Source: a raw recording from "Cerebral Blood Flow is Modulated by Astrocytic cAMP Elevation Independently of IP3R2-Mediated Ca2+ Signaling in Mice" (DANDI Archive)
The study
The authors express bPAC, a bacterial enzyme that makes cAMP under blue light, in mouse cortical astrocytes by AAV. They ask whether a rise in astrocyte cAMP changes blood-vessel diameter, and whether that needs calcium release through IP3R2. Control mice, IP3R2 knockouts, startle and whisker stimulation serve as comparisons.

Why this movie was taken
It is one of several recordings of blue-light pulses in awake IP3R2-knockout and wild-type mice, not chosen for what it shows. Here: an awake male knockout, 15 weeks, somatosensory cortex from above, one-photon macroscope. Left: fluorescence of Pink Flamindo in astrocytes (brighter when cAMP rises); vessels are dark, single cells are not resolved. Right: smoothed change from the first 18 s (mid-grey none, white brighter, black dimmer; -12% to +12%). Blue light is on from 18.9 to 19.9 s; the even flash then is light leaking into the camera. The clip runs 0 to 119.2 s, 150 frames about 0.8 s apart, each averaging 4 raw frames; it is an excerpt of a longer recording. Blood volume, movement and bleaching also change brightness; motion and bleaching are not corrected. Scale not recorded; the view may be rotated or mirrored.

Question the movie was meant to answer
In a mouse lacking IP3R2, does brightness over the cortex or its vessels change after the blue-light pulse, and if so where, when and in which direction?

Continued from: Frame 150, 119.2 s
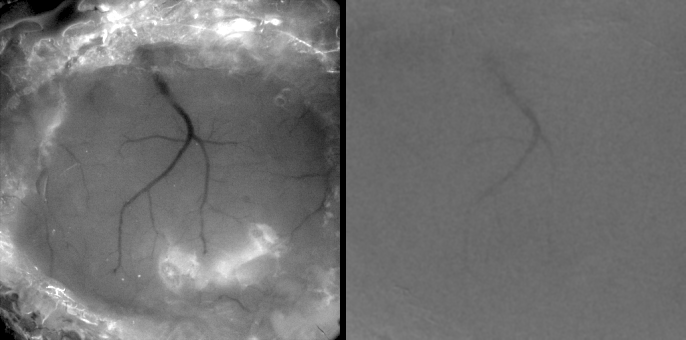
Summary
Astrocytes in this cortex report cAMP through Pink Flamindo, while bPAC lets blue light raise it. Haemoglobin darkens vessels, so their brightness follows blood content and calibre. Before the pulse, the vessel tree already swings between blood-poor and blood-rich states (pale at 4.0 and 13.6 s, dark at 16.0-18.4 s), probably through vasomotion or arousal. Leaked light hides the tissue at 19.2 s and still contributes at 20.0 s.

From 20.8 s the whole exposed cortex, unlike the window margin, stays brighter, most around the intense patch. Brightness grows to 22.4 s, reaching about 3% in the wider cortex and 6-7% in the halo around the patch, holds to about 33 s, is halved by about 45 s and gone by 61.6 s. A plausible sequence is bPAC making cAMP beyond the pulse, then phosphodiesterases clearing it. Growth and a plateau after the flash fit cAMP better than simple fading of photoactivated Pink Flamindo, but do not exclude slow photoactivation. The vessels pale briefly at 21.6 s, are mostly darker than the brightened cortex from 23.2 s, and keep swinging: clearly pale at 80.8 and 84.8 s, dark at 87.2-97.6 s and again at 119.2 s.

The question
Yes for the cortex: brightness rises across the exposed tissue after the pulse, strongest around the patch, and lasts about 40 s. Another recording of this mouse, two of other knockouts and two of wild types show the same kind of lasting rise, so it does not need IP3R2. Without a recording lacking bPAC, a cAMP origin is likely but not proven.

For the vessels, no separable response appears. They brighten with the cortex, and from 23.2 to 39.2 s are mostly darker only relative to it; the sensor's own rise exaggerates this. Trunk contrast and width then are close to those before the pulse (16.0-18.4 s) and long after it (87.2-97.6 s). In the other recording of this mouse the trunk is instead paler than its surroundings at 24-27 s, so no consistent direction emerges. One trial here, with coarse resolution, cannot exclude a small response or show whether vessels need IP3R2.

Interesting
1. The vessel tree keeps reversing without IP3R2, before and long after light. The trunk looks about 5% wider when dark than when pale, and deeper too, as dilation predicts and defocus does not. I am fairly confident that calibre changes; smooth muscle rhythm or arousal may drive it without calcium release through IP3R2. Line scans with pupil tracking, against wild-type littermates, would test this.

2. The shorter main branch barely joins several fillings (73.6, 88.8-97.6 s) but clearly joins the paling at 80.8 s. It may have different tone or simply be too thin for weak darkening to show. Confidence is low; measuring both branches' diameters while identifying arteries and veins would help.

3. The halo surrounds the patch, whose core brightens too, but less than its surround. Astrocytes around it may express more bPAC or sensor, while static glow dilutes the core's change. I am confident of the pattern, not its cause. Histology could map expression; blue pulses without bPAC, or with a cAMP-insensitive sensor, would expose photoactivation.

